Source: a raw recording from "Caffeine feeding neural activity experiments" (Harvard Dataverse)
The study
Five starved, tethered adult female Drosophila expressing GCaMP6f and tdTomato in all neurons were imaged in 4-min trials before, during and after drinking sucrose alone (one fly) or sucrose with 8 (one fly) or 40 mg/ml caffeine (three flies). Controls are pre-feeding trials and the sucrose-only fly; trials of one fly are repeated measures.

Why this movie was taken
It is a post-feeding trial of the only low-caffeine fly, on an air-supported ball, starting 5.1 min after the start of its feeding trial (8 mg/ml caffeine + 8 mg/ml sucrose). Top left: two-photon cross-section of the cervical connective, dorsal up (inferred), 0.48 µm/px across; green GCaMP6f (calcium), magenta tdTomato (anatomy); not motion-corrected. Axons appear as ellipses; the paired giant fibres lie at the dorsal midline. Top right: motion-corrected GCaMP dF/F, black 0 or less, blue 40%, red 100%, orange 200%, yellow 300%, white 400% or more; F0 comes from this trial's dim frames, and residual motion can mimic signal, mainly at edges. Bottom: synchronised side view, head right, scale unknown. There are 243 frames, 0.986 s each, covering 0-239.5 s; each averages 16 scans, and the side view is averaged likewise, so steps are not resolved.

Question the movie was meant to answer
What do connective activity and behaviour look like minutes after low-caffeine feeding, and do they differ from the controls?

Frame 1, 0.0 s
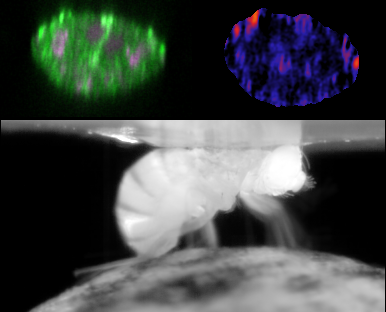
The cervical connective is the fly's neck cable: descending axons carry commands from the brain to leg, wing and abdominal circuits in the ventral nerve cord, and ascending axons report posture and action back. Spiking lets calcium into these axons and GCaMP6f brightens, while tdTomato marks anatomy regardless of activity. This trial asks whether a low caffeine dose, swallowed with sucrose minutes earlier, alters that traffic or the behaviour it accompanies. In flies caffeine promotes wakefulness through dopamine signalling, independently of their one known adenosine receptor, and it can also inhibit phosphodiesterases and open ryanodine receptors (PMC4751479), so arousal and direct calcium effects are both possible.

At the start, the fly is active and probably walking: its legs smear across the one-second average and the ball's speckles are drawn out, as if the legs were turning it. Only some axons are above baseline: a dorsolateral group on one side, a lateral group at the opposite margin, both where residual motion could contribute, and a small central group. Most of the cross-section stays low, and the two giant fibres, large GCaMP-poor profiles at the dorsal midline, show no strong signal. This patchiness fits selective traffic during movement rather than connective-wide calcium elevation. The abdomen is curled under, which alone makes it look round, so its shape says little about the meal.

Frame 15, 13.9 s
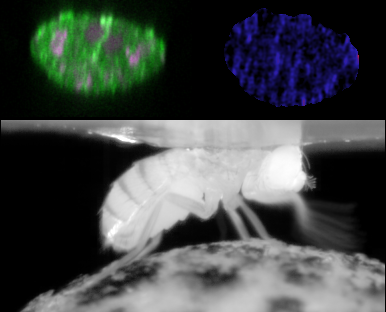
The fly has been walking and now switches behaviour. Through about 13 s all visible legs blur and the ball's speckles smear, so the legs are driving it round. By 13.9 s the ball is nearly still, the middle and hind legs are planted, and only the forelegs sweep ahead of the head, probably rubbing each other. The abdomen straightens and lifts at the same switch.

Connective activity falls with this switch, but not all at once. The dorsolateral and lateral margins are strongest in the first seconds and have already weakened while the fly still walks, so they do not simply mark walking, and tissue shift may contribute there. The small central group stays raised through 11.9 s, weakens at 12.9 s, is faint at 13.9 s and is almost silent a second later, a fall over two to three seconds that fits GCaMP decay after walking ends. Other connective recordings find that most behaviour-related descending axons, and many ascending ones, are tied to walking (PMC9605690, PMC10076225), so these probably carry walking drive or leg feedback. Activity that tracks behaviour needs no direct caffeine effect.

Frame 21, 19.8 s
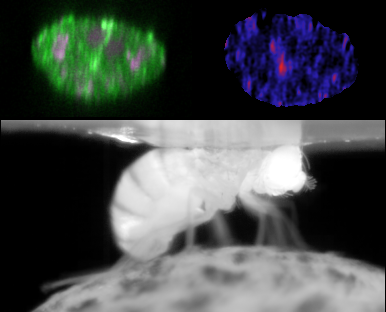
The fly finishes its foreleg bout, pauses, then starts moving its legs and ball again, and the connective becomes more active with it. The forelegs sweep together in the air until about 16.8 s, probably still rubbing, and are planted by 17.8 s. Through this stretch most axons stay near baseline, so foreleg rubbing recruits far less visible traffic here than walking did. That matches a descending-neuron survey in which most recorded cells encoded walking and none best encoded foreleg rubbing (PMC9605690). The exception is a compact dorsolateral pair on one side, which brightens in raw GCaMP too at 16.8-17.8 s, as the rubbing ends and the fly stands, then fades.

At 18.8 s the ball smears and the legs leave their fixed stance, but the central midline group has barely risen. By 19.8 s the legs blur, the abdomen has curled under again and that group is near 100% dF/F, with matching brightening in the GCaMP image, which makes edge motion an unlikely sole cause. These axons could carry locomotor drive, leg feedback or abdominal posture signals, since all change together. The giant fibres show no clear rise. Activity again follows behaviour, without evidence of a separate caffeine effect.

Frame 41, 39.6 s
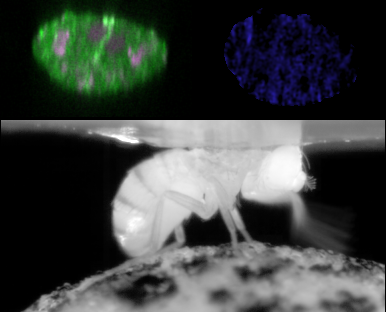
The fly walks in a long bout with brief interruptions, breaks off into foreleg sweeping, walks again for several seconds, then stops to sweep its forelegs once more, and connective traffic falls at each break. Smeared legs and ball show walking through most of 20-32 s. At 28.7 s the forelegs already sweep in the air and the abdomen straightens although the ball still turns, and the central group drops sharply; it recovers as stepping resumes at 30.7 s. At 32.7 s the ball is nearly still and the forelegs sweep, and the central signal falls by more than half, perhaps leaving calcium from recent walking. The legs are moving the ball again by 33.6 s, the central group returns a second later and lasts to about 38.6 s, and at 39.6 s, with middle and hind legs planted, nearly the whole section is near baseline.

The central group therefore follows stepping closely, even through one-second interruptions, and falls when the forelegs leave the ball. Dorsolateral and dorsal-midline patches strengthen at 28.7-29.7 s without clear brightening of the raw profiles, so tissue shift may explain them. The central axons are quiet at 39.6 s despite a still-curled abdomen, which weakens static posture as their sole driver. Because F0 comes from this trial, a sustained caffeine-induced calcium rise would be hidden.

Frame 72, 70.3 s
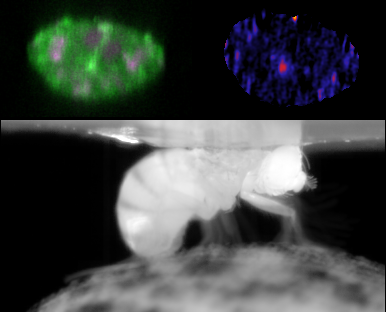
The fly keeps alternating between walking and foreleg sweeping, and the same few axons return with walking. The legs drive the ball at 44.5 s, through a long bout to about 54 s and again around 57-60 s, with foreleg bouts at 43.5, 55.4 and 61.4-64.3 s. The central group rises with each walking bout, reaching about 100% dF/F at 49.5 and 70.3 s, and is quiet in the foreleg bouts, at 55.4 s even with the abdomen still curled. Small ventrolateral profiles on one side reappear with it, so these are probably specific walking-related axons rather than noise. The strong spot at the dorsal edge has no matching raw GCaMP rise, so motion probably produces it.

At 65.3 s the forelegs come down, some legs and the ball move slightly, and the connective is at its quietest. One second later the fly walks and the central group jumps to its usual level; another second on, the forelegs sweep and it has more than halved. Small leg adjustments are therefore not enough, but even a walking burst of about a second recruits these axons. Repeated returns toward baseline show no progressive caffeine-linked calcium build-up.

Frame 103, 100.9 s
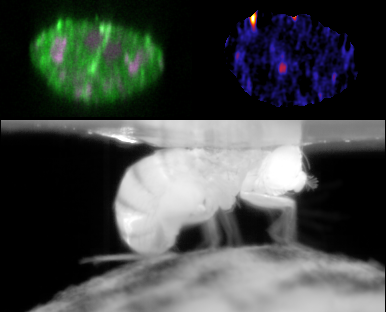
The fly keeps alternating between walking and foreleg sweeping, but one dorsolateral group no longer follows that alternation. The legs drive the ball at 75.2, 85.1, 91.0 and 100.9 s, and the central axons rise each time, though less at 91.0 s. They are quiet during foreleg sweeps at 80.2 s; at 96.0 s, as the ball slows and sweeping begins, they are falling, and they reach baseline by 97.0 s. At 99.0 s both forelegs come down and a rounded structure, probably the tip of a partly extended proboscis, shows beneath the head. The ball is turning by 100.0 s, yet the central axons wait until 100.9 s, so ball motion alone does not drive them.

The dorsolateral group appears on one side by 80.2 s and stays raised through both behaviours, with dF/F over 300% at its centre during walking. The raw GCaMP profiles brighten too, from nearly twice to as much as three times the section's typical level, peaking with the proboscis at 99.0 s. This suggests real calcium in a few axons, perhaps carrying a persistent state, posture or proboscis signal, although shifting tissue over dim edge pixels probably inflates the largest dF/F values. A change this local and one-sided does not look like a general caffeine-driven calcium rise, and this trial alone cannot exclude a selective effect.

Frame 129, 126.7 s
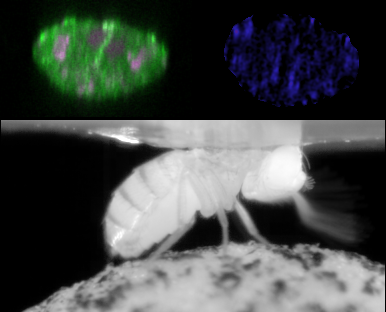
The fly changes how it moves: it probably extends its proboscis partway while still driving the ball, and a different set of axons takes over. During walking at 104.9 s the central axons are raised. At about 107.9 s a rounded structure, probably the proboscis tip, emerges beneath the head and stays out until about 114.8 s. The central axons fall to baseline by 108.9 s although the legs and ball keep moving vigorously. Compact dorsolateral axons brighten instead on both sides from 109.9 s, reaching 100-200% dF/F. Raw GCaMP rises strongly in the same profiles while tdTomato there barely changes, so motion is unlikely to explain them. As the proboscis retracts they fade, and the central axons partly return at 115.8-116.8 s.

Some known ascending neurons are active during proboscis extension (PMC10076225), so the dorsolateral axons may report or accompany it. The forelegs also reach forward with the abdomen curled, so backward walking or pushing at the ball is a rival cause; averaging hides direction.

Both sets fade as the forelegs sweep at 117.8 s and are quiet by 118.8 s. The central axons return with walking at 122.7 s, then fall again as the forelegs sweep and the abdomen straightens at 126.7 s. The central axons therefore mark only some leg-driven movement, and the dorsolateral signal has ended. This rapid switching argues against sustained caffeine-driven calcium in either set.

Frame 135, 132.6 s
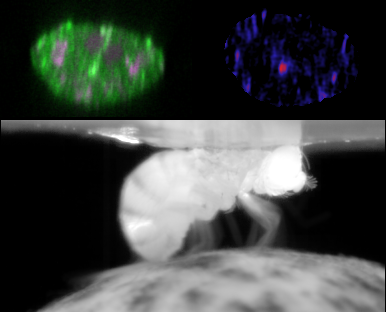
The fly ends its foreleg bout, probably extends its proboscis partway, then starts walking, and different axons come on at each stage. Foreleg sweeping slows through 127.7 s and stops by 129.6 s, with a foreleg back on the ball. The connective reaches its quietest at 128.7 s. At 129.6 s, with the ball still, a rounded tip shows beneath the head and the compact dorsolateral axons brighten, strongly on one side and weakly on the other, in raw GCaMP too. This pairing repeats what happened at 109.9-113.8 s, now without leg-driven ball movement, so it favours a proboscis-linked signal over backward walking or pushing. Preparation for walking or a posture signal remains possible.

Walking starts by 130.6 s, when the legs and ball smear and the abdomen curls under, yet the central axons have barely risen. They reach about 100% dF/F at 131.6 s and persist at 132.6 s with smaller lateral and ventrolateral profiles, while the dorsolateral group fades. The same one-second delay followed the starts at 18.8 and 100.0 s. It fits leg feedback or sustained drive better than a start command, though one-second averaging and indicator lag limit this. The staged recruitment still follows behaviour, and the giant fibres show no clear rise.

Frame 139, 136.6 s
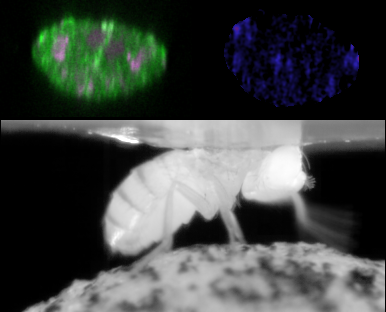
The fly ends this walking bout and returns to foreleg sweeping, and the central axons switch off with it. The legs and ball smear at 132.6 and 133.6 s, slow at 134.6 s, then move vigorously again at 135.6 s as the abdomen uncurls and faint foreleg strokes appear ahead of the head. By 136.6 s the ball is still, the middle and hind legs are planted, and only the forelegs sweep.

The central group stays near 100% dF/F through 135.6 s, including the brief slowing, then drops to a weak signal within one frame, with matching dimming in raw GCaMP. Its persistence while the abdomen uncurls, together with its earlier silence in a curled fly, makes abdominal posture an unlikely main driver; walking drive or leg feedback fits better. The fast fall suggests that spiking drops as walking ends and calcium clears promptly, with no sign of caffeine-prolonged calcium here. The weak, diffuse signal left at both lateral margins may partly reflect tissue shift.

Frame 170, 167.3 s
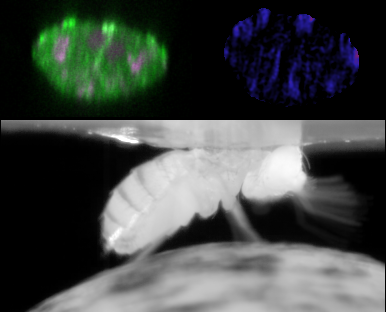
The fly shows its first long stretch of quiet standing here, with its proboscis probably held partly out, and a dorsolateral axon group stays active through most of it. A short stand at 139.5 s already shows the pairing: the rounded tip appears beneath the head and the dorsolateral axons brighten just before walking. After walking at 141.5 s, with the abdomen curled and central axons near 100% dF/F, the forelegs sweep again. At 146.5-147.5 s they rise to the front of the head while the proboscis extends almost fully toward the ball, perhaps during cleaning; the dorsolateral axons stay nearly quiet.

From about 149.4 to 157.4 s the ball is sharp, the visible feet are planted and the rounded tip stays out. The central axons and most of the section are near baseline, but compact dorsolateral profiles brighten from the second frame of this stand, more on one side, in raw GCaMP without a matching tdTomato change. They may report partial proboscis extension, stance or rest; other recordings find ascending neurons for rest and for proboscis extension (PMC10076225).

The fly begins to move at 158.3 s, and one second later the proboscis is in, the central axons return and the dorsolateral spots fade. Walking continues at 162.3 s with a weaker central signal. At 167.3 s the forelegs sweep while the ball still turns, and the central group is quiet. Standing quietly minutes after feeding does not suggest constant caffeine-driven hyperactivity.

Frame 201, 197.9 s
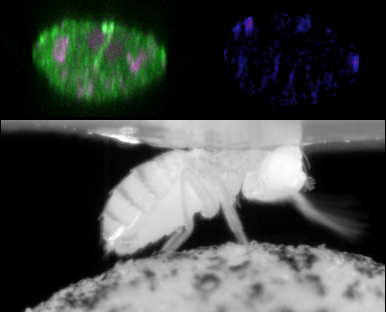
The fly keeps switching between foreleg sweeping and walking, with repeated partial proboscis extensions that recruit the dorsolateral axons unevenly. With the ball still, the rounded tip shows beneath the head at about 171-173, 176-179 and 187-190 s. Flies often extend the proboscis spontaneously without food while resting (PMC10076225), so this need not be a caffeine effect. The dorsolateral axons are modest and fading in the first bout, almost silent in the second, including 177.2 s when the tip is sharp, and clearly raised in the third, peaking near 189 s in raw GCaMP too. They also rise during foreleg sweeps at 169-171 s with no tip visible. Extension alone therefore does not set their activity; its phase, its force or another state must matter. They also do not ramp up over the series, unlike known proboscis-extension ascending neurons that do so during trains of extensions (PMC10076225).

Walking at 182.1 s, with the abdomen only partly curled, brings back the central axons and ventrolateral profiles. They are quiet at 188.0 s and barely rise when movement begins at 190.0 s with the tip still out. They reach their usual walking level at 191.0-192.0 s, dip at 193.0 s as the forelegs sweep, recover briefly at 195.0 s, and fade by 197.9 s as foreleg sweeping continues over a still ball. Connective-wide calcium still returns to baseline.

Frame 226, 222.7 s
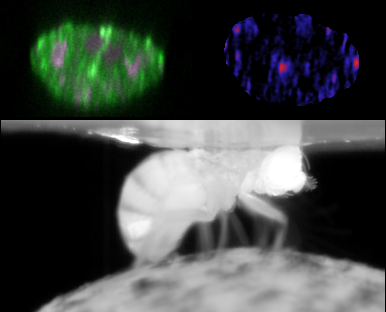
The fly walks briefly, stops to sweep its forelegs, stands quietly, then walks again, and the central axons follow each change. Movement begins at 200.9 s with little central signal; the axons peak at 201.9 s and are silent during sweeping at 205.9 s and quiet standing at 208.8-212.8 s. They are raised again at 214.8, 218.7 and 222.7 s, with a one-second collapse at 221.7 s when stepping falters and the ball slows. Across those walking samples the abdomen curls progressively, yet the central signal stays similar. This again favours walking drive or leg feedback over abdominal posture, with no obvious scaling to ball speed.

The probable proboscis tip shows from 207.8 s and is held out through the stand. A compact dorsolateral pair brightens at 208.8-209.8 s in raw GCaMP, though dF/F rises only modestly, then fades while the tip stays out and the feet stay planted. A sustained stance or a held proboscis therefore does not keep these axons active here; they may mark its onset, or adapt.

From about 217 s a profile at one lateral margin climbs and stays high. It may be real activity but lies where tissue shift could contribute. The near-silence at 205.9 s still shows no lasting caffeine-linked calcium build-up.

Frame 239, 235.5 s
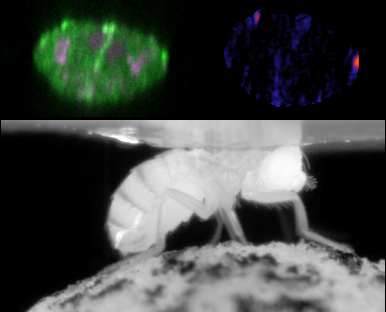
The fly interrupts its walking, resumes it for several seconds, then stops and stands, and the central axons follow each step. At 224.7 s the abdomen uncurls, the ball smears less and the central group fades into weak, diffuse signal. From 225.6 to 233.6 s the legs drive the ball hard, the abdomen curls again and the group holds near 100% dF/F. By 235.5 s the visible feet are planted, the ball is sharp, and these axons are near baseline. Posture and walking change together here, so this interval cannot separate them. The sustained signal does fit ongoing walking drive or leg feedback.

A profile at one lateral margin stays high from 224.7 s through the stop, where tissue shift can inflate dF/F. At the stop a compact dorsolateral spot also brightens in raw GCaMP, this time with no proboscis visible beneath the head, so these axons can become active without a visible extension. The giant fibres show no clear rise. Late in the trial the central axons still switch off promptly, with no visible caffeine-linked build-up.

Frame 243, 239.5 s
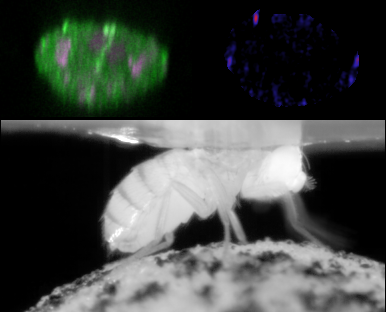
The fly makes one last short burst of leg movement, then ends the trial sweeping its forelegs, and the walking-related axons barely respond. At 236.5 s the legs, ball and abdomen smear, but the central group rises only weakly and diffusely. It stays weak at 237.5 s, as the ball slows and foreleg sweeping begins, and is near baseline by 238.5 s, with the middle legs planted and the ball sharp. Central signal lagged several earlier starts by about a second, so these axons probably need sustained stepping drive or feedback, or this burst was too weak for GCaMP to build up; an equally short burst at 66.3 s did recruit them.

The lateral-margin signal fades during foreleg sweeping. The dorsolateral spot drops out of dF/F at 238.5 s and returns at 239.5 s, when a faint rounded tip shows beneath the head, but its raw GCaMP stays modestly bright throughout, so part of this flicker is probably tissue shift. The trial ends with most of the connective near baseline. Activity has mostly followed behaviour, without visible progressive calcium build-up: section-wide GCaMP ends about a tenth lower than it began, partly matched by fading tdTomato. A steady caffeine effect hidden by F0 cannot be judged here.

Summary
The cervical connective carries descending commands from the brain to the nerve cord and ascending reports of posture and action back. In this fly its visible calcium traffic was sparse and mostly changed with behaviour. The fly alternated between walking and foreleg sweeping, probably rubbing, with short spells of quiet standing (149.4-157.4, 208.8-212.8 and 235.5 s) and, from 99.0 s on, repeated probable proboscis extensions, mostly partial and once nearly full (146.5-147.5 s). A small central axon group rose in walking, to about 100% dF/F (19.8, 49.5, 70.3, 132.6, 225.6-233.6 s), and fell near baseline in sweeping or standing (39.6, 118.8, 205.9, 239.5 s). It lagged many walking starts by about a second (18.8, 100.0, 130.6, 158.3, 190.0 and 200.9 s), so it probably carries sustained walking drive or leg feedback. It stayed quiet in vigorous leg movement at 108.9-113.8 s, when the proboscis was probably out and compact dorsolateral axons brightened on both sides. Those axons rose with most proboscis extensions, but not all, and sometimes without one. The giant fibres showed no clear rise, and calcium never built up across the section.

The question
The movie answers the first half partly and the second hardly at all. In this trial, starting 5.1 min after feeding began, the fly walked, swept its forelegs, extended its proboscis and stood quietly, with selective, quickly reversible connective activity (raised at 132.6 s; near baseline at 128.7, 205.9 and 239.5 s). Nothing visible suggests constant hyperactivity, seizure-like activity or progressive calcium build-up. However, F0 comes from this trial, so a steady caffeine-induced rise would be hidden. An unfed trial of another fly in the study looks broadly alike: the ball moves in a similar share of the trial (just over half), and a central group rises in movement and falls in rest. An unfed trial of a third fly is almost all quiet standing, so individuals differ widely before any caffeine. This fly's own pre-feeding trials and the sucrose-only fly were not compared, and only one fly received this dose. A caffeine effect, as opposed to sugar, satiety or individual habit, cannot be judged.

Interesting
1. Compact dorsolateral axons brightened in raw GCaMP with most probable proboscis extensions: while the legs drove the ball (109.9-113.8 s), before walking (129.6, 139.5 s) and in quiet standing (150.4-157.4 s). They were nearly silent in others (146.5, 177.2 s), faded while the tip stayed out (209.8-213.8 s), and rose at 16.8 and 235.5 s with no tip visible. They could report the start or force of extension, a feeding-related state, or leg load. Known proboscis-extension ascending neurons ramp up over a train of extensions (PMC10076225), which these do not. Confidence is moderate for the association, low for its meaning. Test with proboscis tracking and imaging of identified neurons.

2. The central axons were quiet in one bout of vigorous leg-driven movement (108.9-113.8 s) and in the first second of many walking starts. This could be indicator lag, or a different movement such as backward walking or pushing at the ball that does not use these axons. Confidence is high for the silence, low for its cause. Test with ball-rotation tracking, leg kinematics and faster imaging.

3. The abdomen often curled under in walking and straightened in sweeping (132.6 versus 197.9 s), with exceptions (39.6 s). An unfed fly in the study also curls its abdomen in walking, so a full gut is not needed; coordinated motor output or bracing on the ball is more likely. Confidence is high for the tendency, low for cause. Test by quantifying abdomen angle before and after feeding, with the ball lowered.

